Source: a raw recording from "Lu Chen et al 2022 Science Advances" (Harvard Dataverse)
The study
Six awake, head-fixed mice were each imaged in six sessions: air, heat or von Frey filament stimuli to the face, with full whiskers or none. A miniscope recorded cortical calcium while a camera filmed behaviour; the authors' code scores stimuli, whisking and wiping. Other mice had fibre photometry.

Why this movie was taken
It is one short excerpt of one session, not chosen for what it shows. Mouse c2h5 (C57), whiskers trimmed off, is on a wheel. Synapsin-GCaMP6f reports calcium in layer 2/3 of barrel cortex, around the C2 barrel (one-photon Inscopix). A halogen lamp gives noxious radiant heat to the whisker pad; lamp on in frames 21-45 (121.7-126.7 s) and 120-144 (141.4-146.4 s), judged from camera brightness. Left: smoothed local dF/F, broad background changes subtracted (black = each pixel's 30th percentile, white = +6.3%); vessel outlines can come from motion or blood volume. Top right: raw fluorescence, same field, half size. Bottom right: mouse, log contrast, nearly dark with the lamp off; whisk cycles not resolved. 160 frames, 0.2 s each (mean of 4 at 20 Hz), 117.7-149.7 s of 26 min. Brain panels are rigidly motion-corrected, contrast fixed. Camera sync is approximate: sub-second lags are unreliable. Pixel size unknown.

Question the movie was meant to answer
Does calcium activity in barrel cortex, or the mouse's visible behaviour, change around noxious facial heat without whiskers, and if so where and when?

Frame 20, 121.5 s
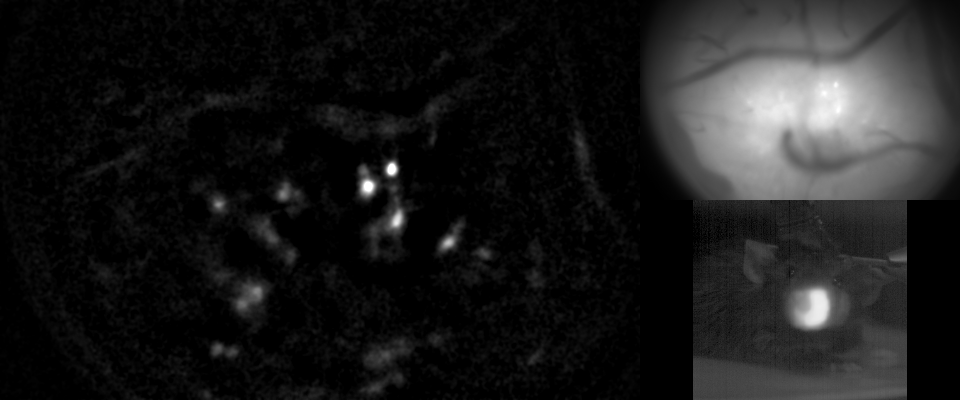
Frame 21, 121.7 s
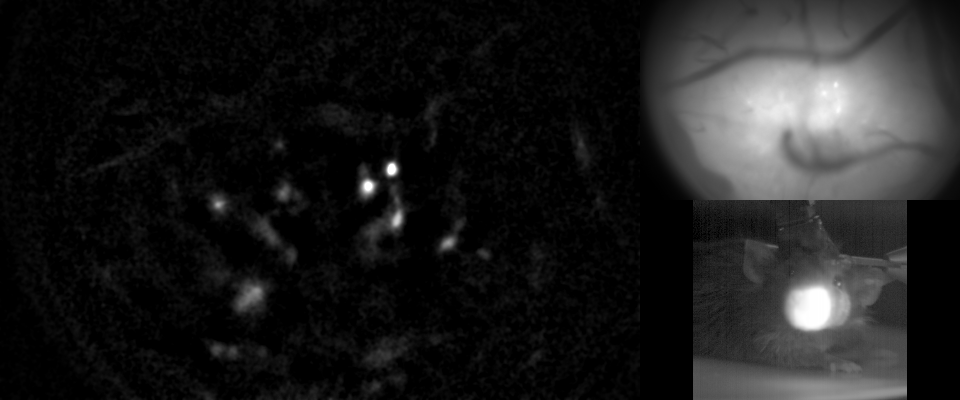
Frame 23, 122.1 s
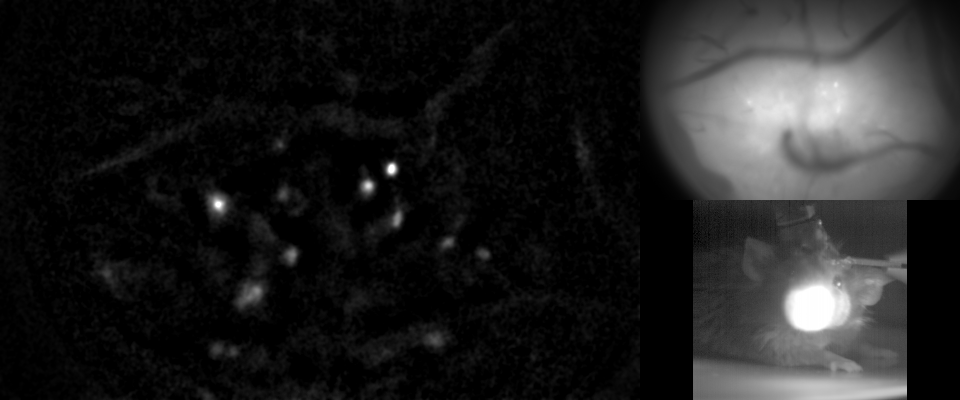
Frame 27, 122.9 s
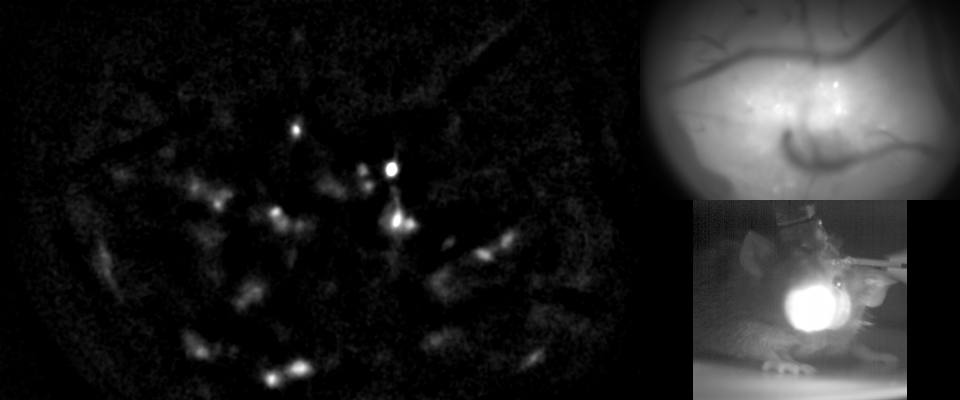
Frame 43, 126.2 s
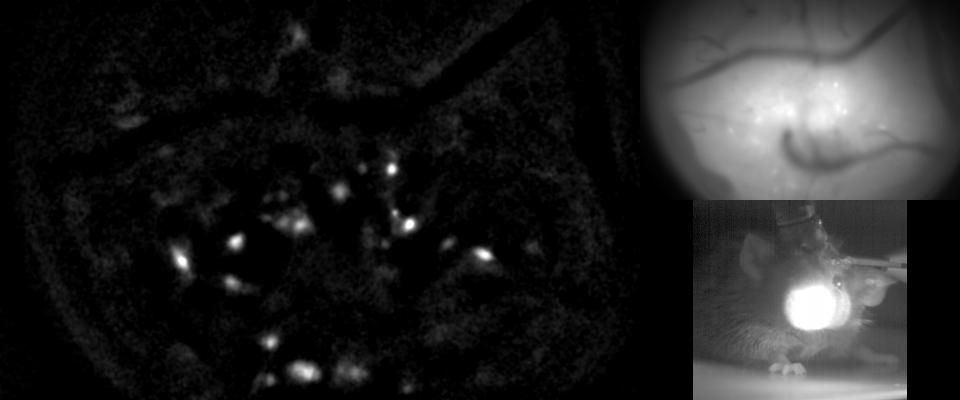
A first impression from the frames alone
A shared cortical event precedes both lamp onsets. Seen: the first event builds from about 120.7-120.9 s, before the lamp glow at 121.5 s. The third builds in two steps from 139.0 and 139.8 s, before the glow at 141.4 s. The quietest cortex (about 136 s) falls between exposures. Inference: if exposures repeat at a fairly regular spacing (here about 19.7 s), the mouse may anticipate them or hear or see a preparatory cue. Such activity would contaminate any pre-stimulus baseline. Only two onsets are shown, the two leads differ (about 0.7 s and 1.5-2.4 s), the third event came with a step, and the camera sync is approximate, so chance remains likely.

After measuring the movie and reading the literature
Two pre-heat cortical bursts, probably coincidence
In one mouse, about a quarter of the measured touch-cortex spots lit up one to two and a half seconds before each of two painful heat pulses, but across six recordings activity does not rise reliably before heat, so ordinary spontaneous activity is the likelier cause, although two pulses cannot settle it.

The tests that would decide this could not be run: all lamp onsets of the 26 min session, omitted or jittered pulses, a sound log, and sessions without heat. What follows rests on two onsets in one mouse and ten in five other recordings.

The first reader saw something real. In c2h5, spots of cell size in barrel cortex brighten before 2 of 2 heat pulses. The first event grows from frame 15, about 1 s before the bulb glows. The later one climbs in two steps, 2.6 and 1.6 s before glow. Ten and eleven of 42 spots join, with modest overlap of five, against 2.6 expected (p=0.06). The first event was checked in raw fluorescence and is there; image shifts are at most 0.1 pixel around both.

The proposed meaning, anticipation or a preparatory cue, is not supported beyond this movie. Across twelve onsets in six recordings (five mice), activity does not rise reliably before the lamp: +0.15 SD, 5 of 12 positive, p=0.97, and no better with four other windows. The same traces show a rise after lamp-on at 12 of 12 onsets (p=0.0005), each exceeding every sham onset in its session.

Several measurements go the other way. Within c2h5, none of 38 other lamp-off windows held such an event. Counting events of at least 20% of spots, 4 of 12 onsets were preceded, against 1.9 expected; the excess comes from c2h5 and c2h1 and disappears at other thresholds. With a 3 s window, c2h2 also has both onsets preceded, though events are common throughout that session. I therefore lowered coincidence to about 70% and keep anticipation or a cue at about 18%. By rough arithmetic, a pair like this has about a 7% chance in one session, and perhaps one in three over six.

What drives the events is untested. The later one begins at the only paw jump in the preceding 12 s (frame 108), but its larger second step has no separate jump, and no movement was found for the first. Whisking and small face movements cannot be resolved. Movement-linked rises are known in this layer without touch (PMC6565743), and spontaneous whisking alters firing there (PMC10860602). Rats expecting a cued noxious laser showed increased cue responses in cingulate but not in primary somatosensory cortex (PMC2531182).

A sync error of about 1 s could make the first event a lamp response, and response latencies do not exclude it; covering both events needs at least 1.6-2.6 s. Averaging and display scaling sharpen the events but do not create them. Excerpting could make a coincidence look like a rule. The source paper was not readable (a check is the record only).

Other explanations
1. Anticipation from timing, or an unlogged preparatory cue (sound, experimenter movement): about 18%. For: 2/2 onsets, none elsewhere in the excerpt's lamp-off windows, spacing regular at 19.7-20.6 s (metadata). Against: unequal leads, no mean rise across six recordings, event 3 fades before the lamp. Missing tests: all onsets of the 26 min session, omitted or jittered stimuli, sound log; none can be run here.
2. Camera-miniscope sync error: about 8% for event 1, <2% for both. A shift of about 1 s would make event 1 a lamp response. Latency does not exclude this: the main movie's half-rise is 9 and 11 frames after glow, others 7-25. Covering event 3 needs >=1.6-2.6 s. The paw step matching event 3 supports near-correct sync only weakly.
3. Image artefact (lamp leak, motion, display): about 2%. See tried_and_rejected.
4. Leftover response to the previous exposure: unlikely for event 3 (activity near zero by frame 90); untestable for event 1.

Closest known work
Nearest: PMC6565743 (opened in passages). Head-fixed mice, barrel cortex; running without touch raises activity for seconds, 32% of L2/3 cells up at running onset, only 3% at whisking onset. Same: movement-linked rises in barrel L2/3 without touch. Different: two-photon, measured running, no pain. Left as new: only the timing before two noxious heat pulses, which is not established as more than chance.
PMC10860602 (opened in passages): spontaneous whisking changes spike rates of a subset of barrel cortex neurons; electrophysiology, no heat.
PMC2531182 (opened): rats, tone then noxious laser; expectation raised cue responses in ACC, not in MD or SI. Argues against a strong S1 signal for a certain cue; it also cites human imaging that does find anticipatory SI activation, which goes the other way. Different: rat, explicit cue.
PMC9243138 (not opened; start of abstract): nociception in barrel and dysgranular S1.

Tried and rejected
Lamp warm-up before visible glow: bulb flat until the glow frame. Motion: shifts <=0.1 pixel. Background subtraction: six of six spots checked also rise in the raw panel (event 1 only).
Averaging: 0.2 s bins can blur an onset by about one frame, not by 5-13 frames. Display floor: black is the 30th percentile and 30% of pixels are clipped at frame 92, which exaggerates the contrast between quiet cortex and event, but cannot create the raw rise. Excerpting: only two onsets of a 26 min session are kept, which is exactly what could make a coincidence look like a rule.
Camera ear, snout and wheel crops: peaks about every 10 frames throughout (flicker), unusable. My first null was contaminated by the events and is replaced by a check.

